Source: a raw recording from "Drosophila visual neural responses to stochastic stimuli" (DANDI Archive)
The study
The authors image neurons of the motion-detection circuit in the optic lobe of living Drosophila by two-photon microscopy during visual stimulation. They alter ion channel expression in single cell types to ask how input timing sets the speed tuning of the direction-selective T4 (light edge) and T5 (dark edge) cells.

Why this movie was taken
It is one of many recordings, not selected for what it shows. By its label (T4T5_GC6f_CT1) it is a genetic control, a female with the driver for the amacrine cell CT1 but no manipulation. T4 and T5 carry GCaMP6f, brighter when calcium rises. Left: fluorescence, fixed contrast. Right: dF/F against each pixel's 25th percentile in this clip, -38.5% (black) to +494.2% (white), dim pixels damped. Raw frames 1-780 of 12762, 4 averaged per frame: 195 frames, 0 to 59.69 s at the stated 13 Hz (a header says 3 Hz, taken as an error). Smoothed by 1 px, enlarged 2x. Stored frames appear already motion-corrected, so black margins and jumps can occur; bleaching is uncorrected. Stripes or uniform flicker are probably stray stimulus light. The stimulus shown, scale and orientation are not recorded.

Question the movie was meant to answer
Do T4 and T5 calcium signals change during the session in an unmanipulated control, and if so where and when?

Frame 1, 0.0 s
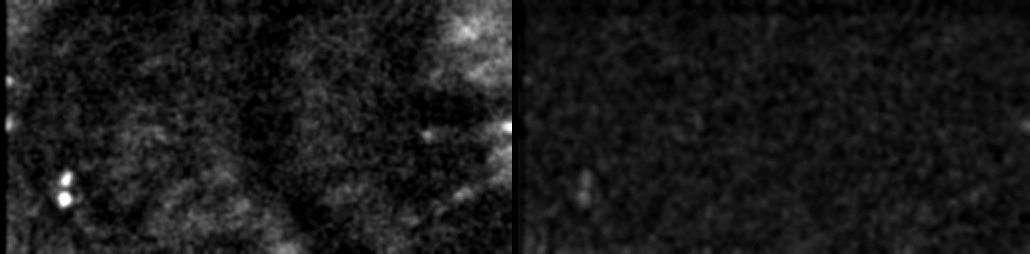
T4 and T5 are the fly's first strongly direction-selective visual neurons. T4 dendrites in medulla layer 10 compare inputs from neighbouring points in the eye for moving light edges, and T5 dendrites in the first lobula layer do so for dark edges. Both send axons to four lobula plate layers, one per preferred direction. Calcium entering a depolarized T4 or T5 cell makes its GCaMP6f brighter. CT1, one huge amacrine cell, reaches both dendritic layers, and its column-sized terminals work almost independently; from other work, it supplies GABAergic inhibition that sharpens direction tuning. The study asks how the timing of such inputs sets preferred speed. Here CT1 is unmanipulated, so any response should reflect the normal circuit.

At the start most of the population is quiet. Faint, mottled GCaMP6f fills two broad areas separated by a darker band, probably neuropil packed with fine T4/T5 processes, though layers cannot be assigned without the orientation. Nearly all of it sits close to its own baseline in dF/F. The exception is a pair of compact, bright profiles beside the neuropil, modestly above baseline: perhaps active terminals or somata, but one frame cannot separate calcium from dense label or slight motion. The brighter tissue at the opposite edge shows no matching dF/F rise, so its brightness probably reflects more indicator or resting calcium.

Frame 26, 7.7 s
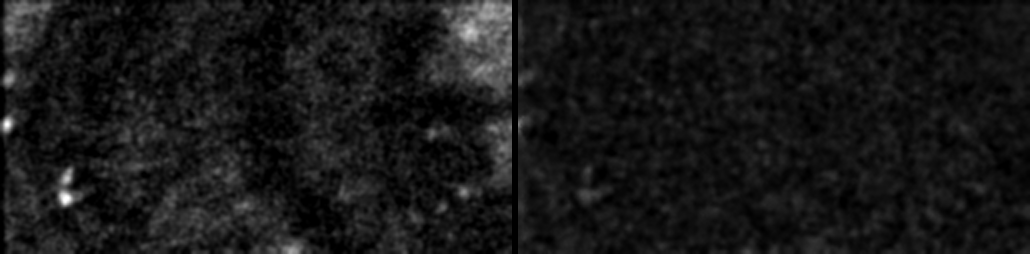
The T4/T5 population stays quiet for these first 7.7 s: GCaMP6f in both neuropil areas keeps its faint mottling, and no group of processes rises together in dF/F. Other work shows that T4 and T5 respond weakly without motion in their preferred direction, so the circuit is probably seeing no effective motion, though the unrecorded stimulus leaves this open.

The paired bright profiles lose their small excess over baseline by about 3.7 to 6.5 s, the upper one dimming most, then show a faint trace again at 7.7 s. Slow calcium clearance could do this, but so could a slight change of focus. The latter deserves weight because the tissue is shifting: two compact profiles at the near edge become brighter and more complete as the margin there narrows, while a bright one at the opposite edge leaves view. Those edge changes are therefore better read as brain movement than as neurons becoming active or silent.

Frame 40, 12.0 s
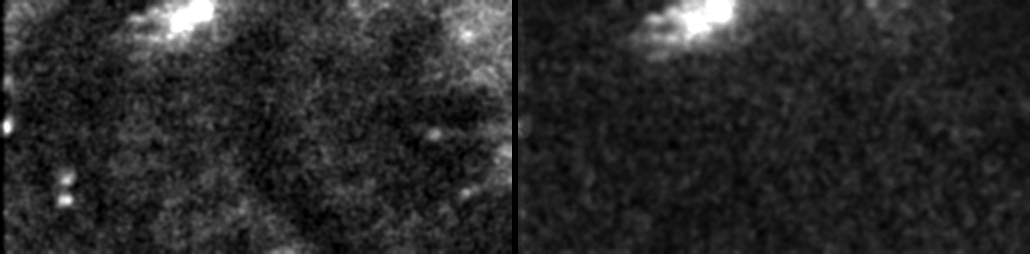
A local group of T4/T5 processes has switched on, the first clear calcium response in this recording. After a trace at the very edge at 11.7 s, GCaMP6f rises by 12.0 s to the top of the dF/F scale, roughly fivefold above baseline, at the edge of one neuropil area, with finger-like extensions reaching inward. Tissue shift is a poor explanation, because the paired profiles and other landmarks hold their places across the rise.

T4 and T5 are retinotopic, so a patch this confined probably means that an effective moving edge has entered one small part of the eye's view while cells viewing elsewhere stay unexcited. The stimulus itself supports this. An even lift in the darkest tissue, which is stray light rather than calcium, has grown steadily since about 8 s, and it grows over the same seconds in other flies of this dataset. The scene is therefore brightening slowly, as when a light edge sweeps across it, which points to T4 as the likelier responder and makes spontaneous activity less likely. A weaker rise near the same edge of the second area may be a related response.

Profiles at opposite margins appeared and vanished reciprocally from 8.3 to 10.5 s, supporting the earlier movement reading.

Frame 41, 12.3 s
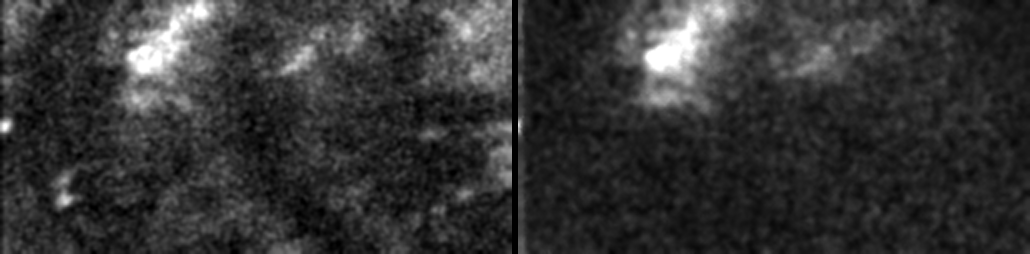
The T4/T5 response is moving across the neuropil. Within about 0.3 s, processes deeper in the first area have risen to the top of the dF/F scale, while those at the edge that fired first are already dimming. A weaker band of activity lies just ahead of the bright core, probably the next processes being recruited. The paired profiles shift far less than this, so tissue movement cannot carry the patch inward.

Neighbouring columns view neighbouring points of the eye, so this sequence is what a moving edge would produce as it excites one set of columns after another. The fading tail fits calcium clearance and GCaMP6f's decay behind it. A spontaneous wave passed between neurons remains possible.

The second area now responds clearly, as a weaker streak also farther in. This strengthens the earlier suspicion that the two responses are related: both areas may hold maps of the same part of the view.

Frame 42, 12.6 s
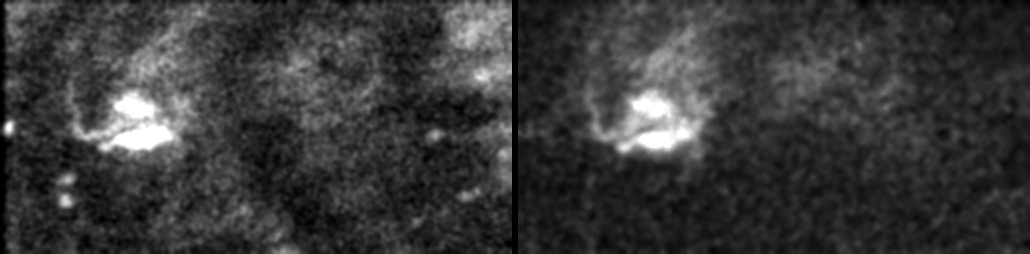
The T4/T5 response has advanced again. Processes in the weakly active band seen ahead of the core at 12.3 s now include a compact patch at the top of the dF/F scale, supporting the idea that they were being recruited. A second, elongated patch has switched on deeper still, where tissue was at baseline 0.3 s ago. The previous core is already dim, leaving a faint trail toward the edge. The paired profiles barely move, so this remains a calcium change, most simply a moving edge reaching successive columns.

Calcium now outlines individual structure: a thin, bent process runs from the deeper patches out to one side. It is probably the neurite of one strongly driven cell, and the patches may be arbors or terminals, but whether they share a cell cannot be traced.

The second area's streak has softened into a weaker haze, but the haze lies deeper than the streak did, almost level with the activity in the first area. Its response has therefore moved inward too, as it would if both areas map the same part of the view.

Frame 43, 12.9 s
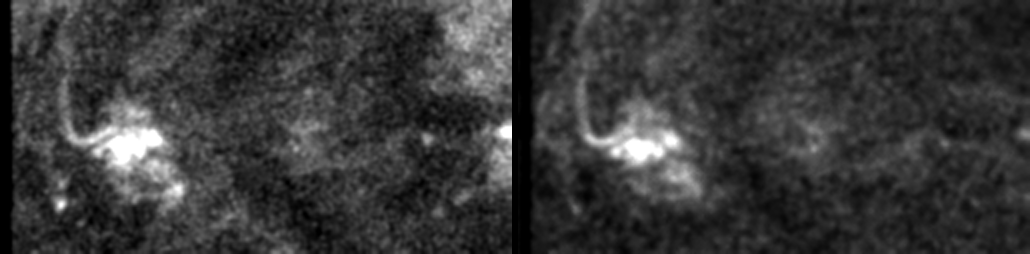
The T4/T5 response is still passing inward, but its peak has lingered. The tissue slid slightly sideways with the paired profiles; allowing for that, the brightest core is largely the same deeper patch as at 12.6 s, now more compact. The patch behind it has faded to haze, while processes farther ahead have risen from baseline to a moderate level, probably the next columns being recruited by the moving edge.

The thin neurite is slightly brighter and can be followed farther, around its bend and toward the edge of the field. Its calcium is holding or rising as one of the nearby patches decays, which suggests a lag between arbor and neurite, perhaps because depolarization or calcium spreads along it; a small focus change could also reveal more of it. It may lead toward a soma, but none is visible.

The second area now has a weak, compact response deeper than its haze of 0.3 s ago, again nearly level with the first area's core. The two areas are advancing together, which strengthens the case for matched maps.

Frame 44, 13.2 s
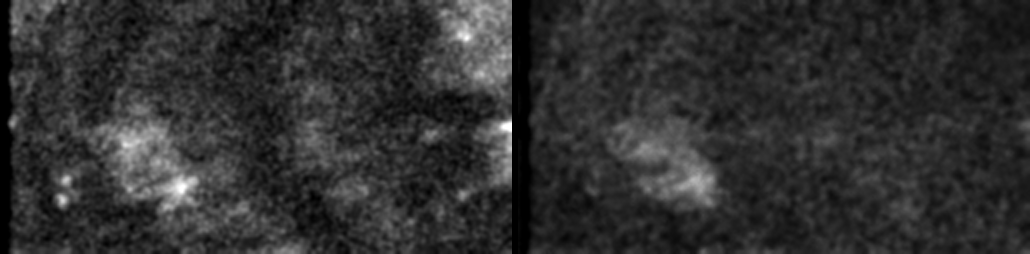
The strong T4/T5 response is nearing its end, but the front has taken one more step. Within 0.3 s the bright core falls from above 400% dF/F to about a third of that, and the thin, bent neurite can no longer be followed. The group ahead of the core, on the side away from the neurite, has instead risen by about a third to its own peak, and is now the brightest part. These are probably the last columns the edge excites within this plane, since no comparable patch switches on beyond them. Behind them calcium is being pumped out while GCaMP6f unbinds.

The drop is steep but possible for GCaMP6f, and a thin neurite can clear calcium quickly. Some of the loss may still be a focus change, because the paired profiles also look different, the upper one now more distinct. The second area's weak response fades over the same interval, so both areas quieten together, consistent with a shared visual drive.

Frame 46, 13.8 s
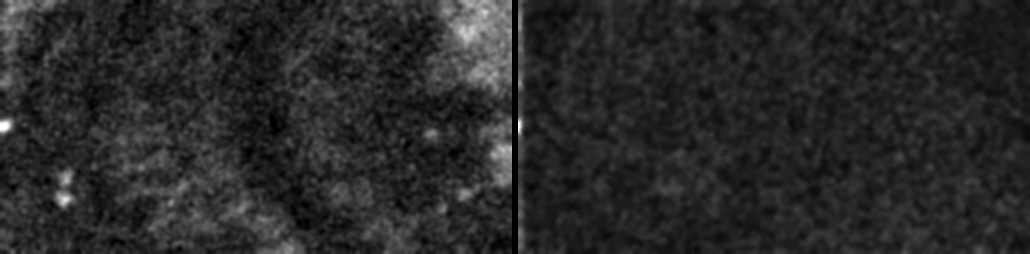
The T4/T5 population has returned to rest. Activity in the first area falls quickly by 13.5 s, when only a weak spot remains in the group that was brightest at 13.2 s, and by 13.8 s that spot has merged into its surroundings. The last-active cells are therefore the last to fade, as expected if drive has ended and calcium is pumped out while GCaMP6f unbinds. The rate of decay, about 0.6 s, is plausible for this indicator.

The brain moves briefly around 13.5 s, blurring the paired profiles, but they are compact again and back in place at 13.8 s while the response stays absent. This makes true calcium clearance more likely than focus loss. The second area is also quiet.

The whole response lasted roughly 2 s. An even lift does remain everywhere, but it is just as strong in the dark band between the areas, so it is stray light and not lasting calcium. That light has now stopped rising. The cells thus answered while the scene was brightening and fell silent as it levelled off, as expected of neurons that respond to a passing light edge and not to steady light.

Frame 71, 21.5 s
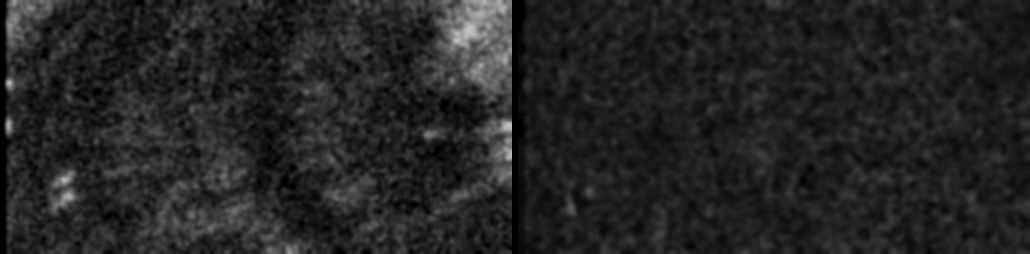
The T4/T5 population stays at rest after its response. GCaMP6f in both neuropil areas remains faint and mottled, and no local group of processes rises again above its surroundings, including those that were strongly driven at 12 to 13 s. A second response as strong and as long as that one should have stood out. Throughout this silence the stray light stays on a bright plateau, beginning to fall only at about 21.5 s. The scene was therefore lit but not changing in overall brightness, and steady light did not keep these cells active. This is what motion detectors should do, although motion that leaves overall brightness unchanged cannot be excluded.

The paired profiles help explain their own earlier signal. While the tissue is steady they are bright but at baseline in dF/F, so they probably hold dense indicator or high resting calcium. They rise slightly above baseline at 16.3 s, just as the tissue shifts sideways, and at 21.5 s another shift smears them and leaves only displaced traces. Their small excess at the start was therefore probably movement too, rather than activity followed by slow calcium clearance.

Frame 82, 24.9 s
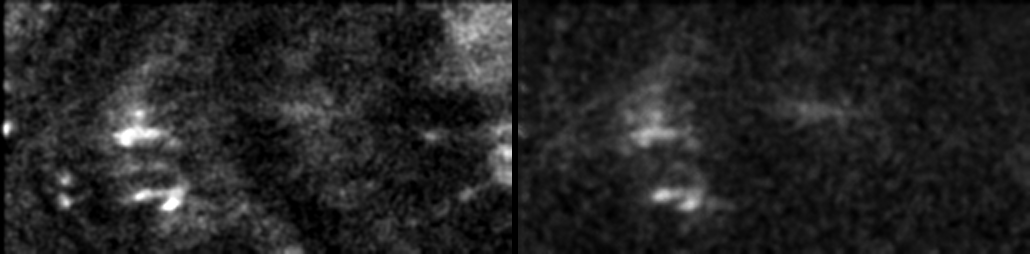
The T4/T5 population responds again, in the same manner as before. The first sign is a faint oblique process along the margin at 23.7 s. By 24.3 s it is brighter, and GCaMP6f has risen in a patch at the edge of the first area. By 24.9 s that patch has faded and two elongated groups deeper inside are strongly active, with a weak trail behind them and weakly active processes between. The tissue shifts at 24.3 to 24.6 s, but the paired profiles are back in place at 24.9 s without gaining calcium, so movement cannot explain this.

This inward sequence begins about 12 s after the first, but now while stray light is falling: the scene has been darkening since about 21.5 s, as it does in other flies of the dataset. A dark edge following the path of the earlier light edge would explain that, with T5 now the likelier responder in place of T4. One strip of tissue answering both would fit a lobula plate layer, where T4 and T5 cells with the same preferred direction end together (PMC5582866), though the layer is not identified here.

The second area again responds more weakly, first faintly near its edge and then as a deeper streak, strengthening the case for related maps of the view.

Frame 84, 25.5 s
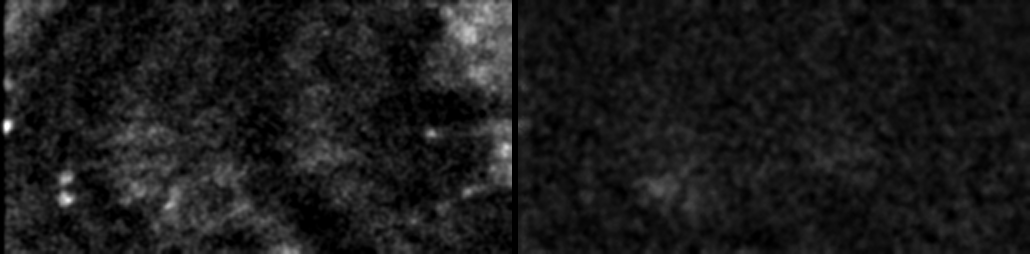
The second T4/T5 response is ending, from the edge of the first area inward. By 25.2 s the shallower group has dimmed sharply while the deepest still holds high calcium. By 25.5 s that group too is only a weak haze, and no cells farther in have been recruited. Because it held its level and then fell within 0.3 s, its drive probably continued until about 25.2 s and then stopped, as when an edge leaves these cells' view. The paired profiles remain sharp and in place, so focus loss is an unlikely cause, and this makes the similarly steep fall at 13.2 s easier to accept as calcium clearance.

The processes between the two groups rise at 25.2 s, after the deeper ones. Recruitment is therefore not a strictly ordered inward march; weaker drive or different input delays could explain it.

The second area forms a weak patch deeper than its streak, then fades too. Both areas again quieten together after about 2 s, favouring shared visual drive.

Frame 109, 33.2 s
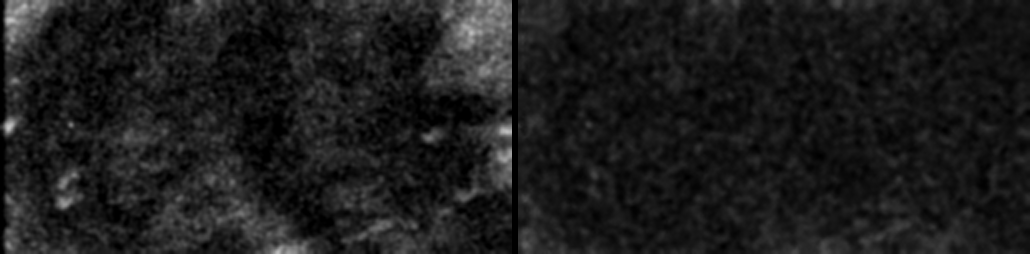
A third T4/T5 response occurs about 2.5 s after the second ended, and it is of a different kind. At 28.0 s, GCaMP6f is high in a compact group near where the second response ended, with a weaker process reaching deeper and an oblique band along the near margin. The paired profiles are in place and at baseline, so a real calcium rise is likely. Over the next 1.2 s the activity creeps slightly deeper and fades, by about 29.5 s, far more slowly than the earlier sweeps, and the second area shows no clear response.

Stray light is low and nearly steady throughout, so no light or dark edge large enough to change overall brightness accounts for this. Motion that leaves brightness unchanged, or spontaneous activity, remains possible; another control fly has a small local rise at about 27 to 28 s. Tissue at the near corner also brightens from 28.3 s and stays bright to about 33 s, so a shift in depth may have brought the marginal band into view. That band thins to a curved line, still faint at 30.8 s and gone by 32.0 s.

By 33.2 s the first area is at rest, the paired profiles are distorted by motion, and the second area has a few faint streaks deep inside as stray light just begins to rise.

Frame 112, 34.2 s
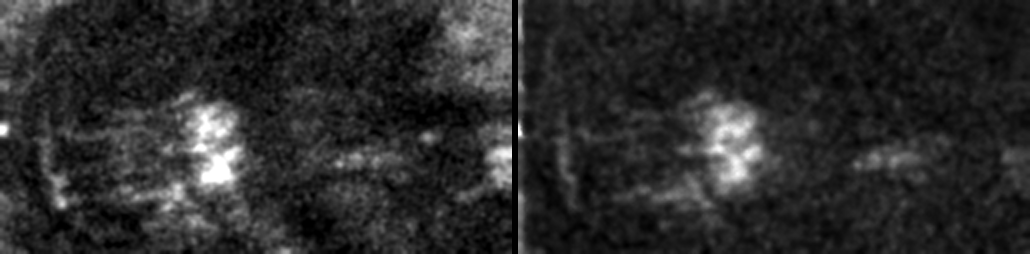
The T4/T5 population responds a fourth time, and more of the cells' wiring now shows. The first sign is in the second area, where streaks and then a haze appear deep inside at 33.2 to 33.5 s. At 33.8 s GCaMP6f is high in a compact patch of the first area, bordering the dark band. By 34.2 s a larger neighbouring group has joined it, and the centre of activity has moved along that border while the first patch has not yet faded. The second area's streak moves the same way, from deep inside toward the edge of the field. Stray light is climbing again, so a second light edge, probably driving T4, is the simplest cause.

This movement is opposite to that of the first two responses, which entered at that edge and ran inward.

Thin, roughly parallel processes extend from the active groups toward a curved line that brightens at the margin and runs into the lower of the paired profiles. They are probably neurites carrying depolarization or calcium from active arbors into a common bundle; the profiles may be part of that bundle, so they may not be entirely inactive.

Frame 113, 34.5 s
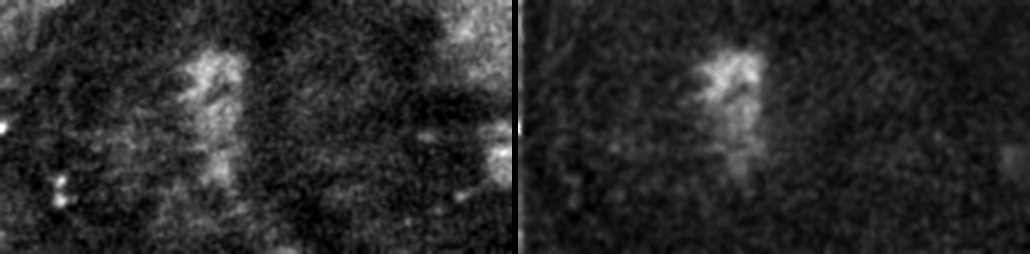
The fourth T4/T5 response is travelling along the dark band. In 0.3 s, processes that were near baseline, just beyond the active group and on the side away from the paired profiles, have reached high calcium, while the groups active at 34.2 s have fallen to a graded tail, weakest farthest behind. Landmarks near the second area hold their places, so tissue shift cannot account for this. An edge exciting successive columns would produce it.

The front runs back toward the edge of the field where the first two responses began, so its direction is reversed. It also runs in a different strip: this activity hugs the dark band, whereas the deeper part of the earlier responses lay farther from it. In the lobula plate, cells preferring upward and downward motion end in neighbouring layers, as do cells preferring the two horizontal directions (PMC5582866). Two adjacent strips answering opposite sweeps are what such opponent layers would show, although the layers cannot be named without the orientation.

The parallel neurites, marginal line and second area's streak have faded. The paired profiles reappear sharply near baseline just as the line vanishes, so a small focus change may contribute, and their suggested link to active neurites is weaker.

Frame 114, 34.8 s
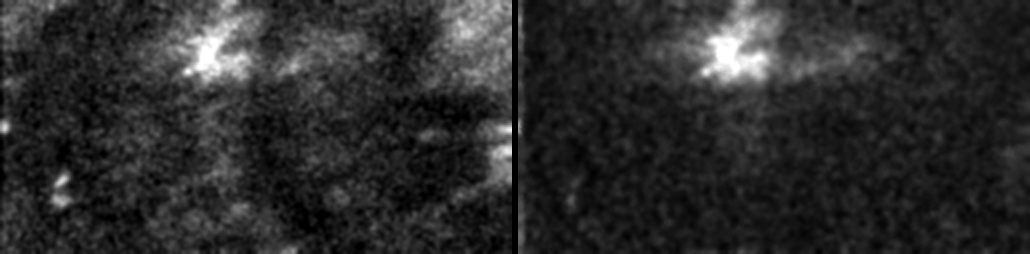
The fourth T4/T5 response keeps advancing along the dark band and strengthens. Processes at the leading edge of the group active at 34.5 s, and others just beyond that were near baseline, now form a core at the top of the dF/F scale, with weaker branches reaching the margin of the field. The cells behind have fallen to a faint haze as calcium clears. The paired profiles stay in place with only a faint trace of change, so tissue shift cannot explain the advance, which supports a moving edge exciting successive columns. The stronger peak may mean that these cells are better driven or fire more in step, or that densely packed processes lie here.

The second area responds again, as a weak, elongated streak directly across the dark band from the core. That alignment is good evidence that the two areas map the same part of the view side by side, perhaps with different cell types or compartments, although shared spontaneous input remains possible.

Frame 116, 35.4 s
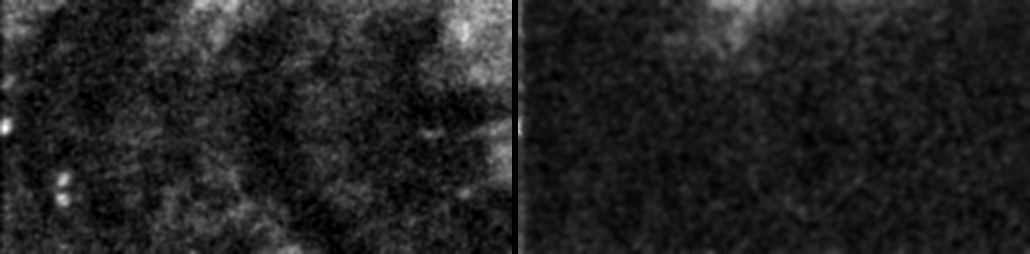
The fourth T4/T5 response reaches the margin of the imaged tissue and begins to fade. At 35.1 s the calcium peak has moved on along the dark band to the very edge of the field, where the first two responses entered, while the previous core has dropped to haze. A side branch leading away from the band has also risen, perhaps an arbor or neurite of strongly driven cells. By 35.4 s the cells at the margin have fallen to roughly half their peak and no cells behind them remain active. The steady paired profiles make tissue shift an unlikely cause, and the continued advance further favours an edge exciting successive columns.

Because the peak lay at the margin, the edge may still be driving cells outside the field. What is visible here is calcium clearing from the columns already passed, about 2 s after this response began, much as in the first two.

The second area's streak advances level with the first and is at least as strong at 35.1 s as at 34.8 s, then falls with it, so the two areas again move and quieten together, supporting matched maps.

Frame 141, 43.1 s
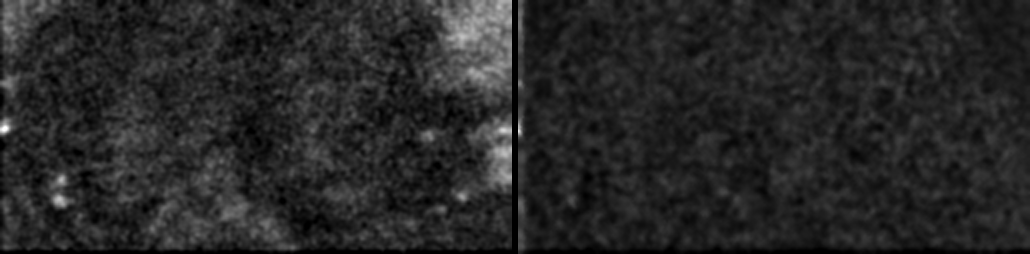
The T4/T5 population is back at rest. The calcium left at the margin after the fourth response has cleared by 36.0 s, and from then to 43.1 s GCaMP6f in both areas stays faint and mottled, with no group of processes rising above its surroundings. The paired profiles remain visible and at baseline, shifting only slightly at 43.1 s, so the imaging plane is largely preserved and lost focus is unlikely to hide a strong response. One lasting about 2 s should have been caught.

The strongly driven cells keep no visible raised calcium, so each response appears to need fresh drive. The stray light explains this silence. It climbs until about 38 s and then holds a bright plateau, as it did after the first response, and over the same seconds as in other flies. The last of the brightening drives no cells in this plane, as expected if the edge has already left their part of the view, and steady light then leaves them quiet.

The even rise in brightness between 36 and 38 s appears in the dark band as well as in the two areas, so it is stray light and says nothing about resting calcium or bleaching.

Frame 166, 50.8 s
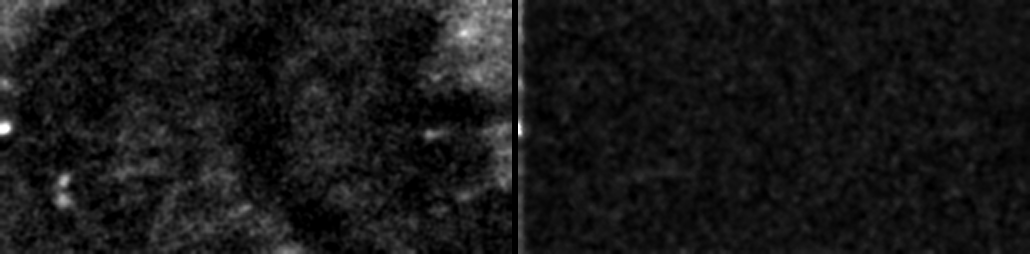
The T4/T5 population gives a fifth response, and it is another travelling one. Both areas are at rest at 45.8 s. By 46.2 s GCaMP6f is strongly raised in two compact groups facing each other across the dark band, about threefold above baseline in the first area and twofold in the second. Over the next 1.2 s the activity in both moves side by side toward the edge of the field, weakening and spreading as it goes, and it is gone by about 47.7 s. The steady paired profiles argue against tissue shift. The path and direction match the fourth response, and here the second area answers about as strongly as the first, good evidence for matched maps.

Stray light falls from about 46 to 50 s, as in other flies, so the scene is darkening. A dark edge moving the way the previous light edge did would explain this, with T5 the likelier responder, just as the second response followed the first. The later, even darkening is this loss of light and not falling calcium.

A fine process lights up beside the paired profiles at 46.2 to 46.8 s, and an oblique one near the edge of the field at 47.1 to 47.7 s. That oblique process was the first to light in the second response and is now the last, as expected of neurites serving successive columns when the sweep is reversed.

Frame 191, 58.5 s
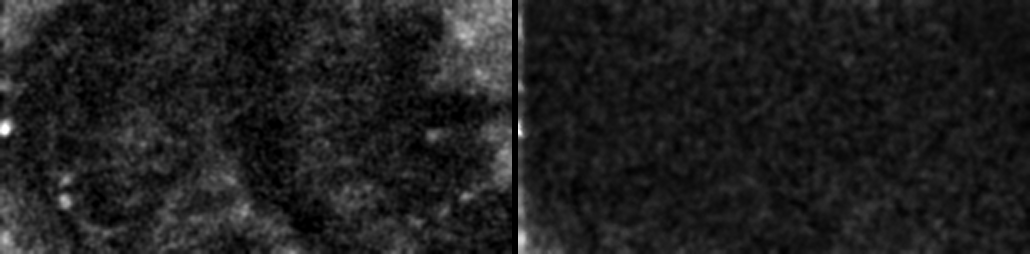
The T4/T5 population gives a sixth, small response and returns to rest. At 54.5 to 54.8 s, GCaMP6f is moderately raised in one elongated group within the first area, which was near baseline at 54.2 s and almost is again by 55.1 s. The brain moves at 54.8 s, when the paired profiles dim, but at 54.5 s they are in place while the patch is already clear, so a brief calcium rise in a few columns is the better explanation. It does not travel, and the second area gains only a diffuse haze, too weak to support matched drive.

Fine parallel processes along the near margin appear first, from about 52.6 s, and are strongest at 53.8 s while the paired profiles are steady; one faint line persists at 56.0 s. They may be active neurites, but tissue at the near corner brightens over the same seconds, so a shift in depth may have brought them into view. The same marginal lines and corner accompanied the third response. As then, stray light is low and nearly steady, so no edge that changes overall brightness explains either event.

The brightening at the near margin from 56.6 s is too far from the two areas to call a response. By 58.5 s both areas are at rest, with no sign of lasting calcium elevation, and stray light has begun to rise.

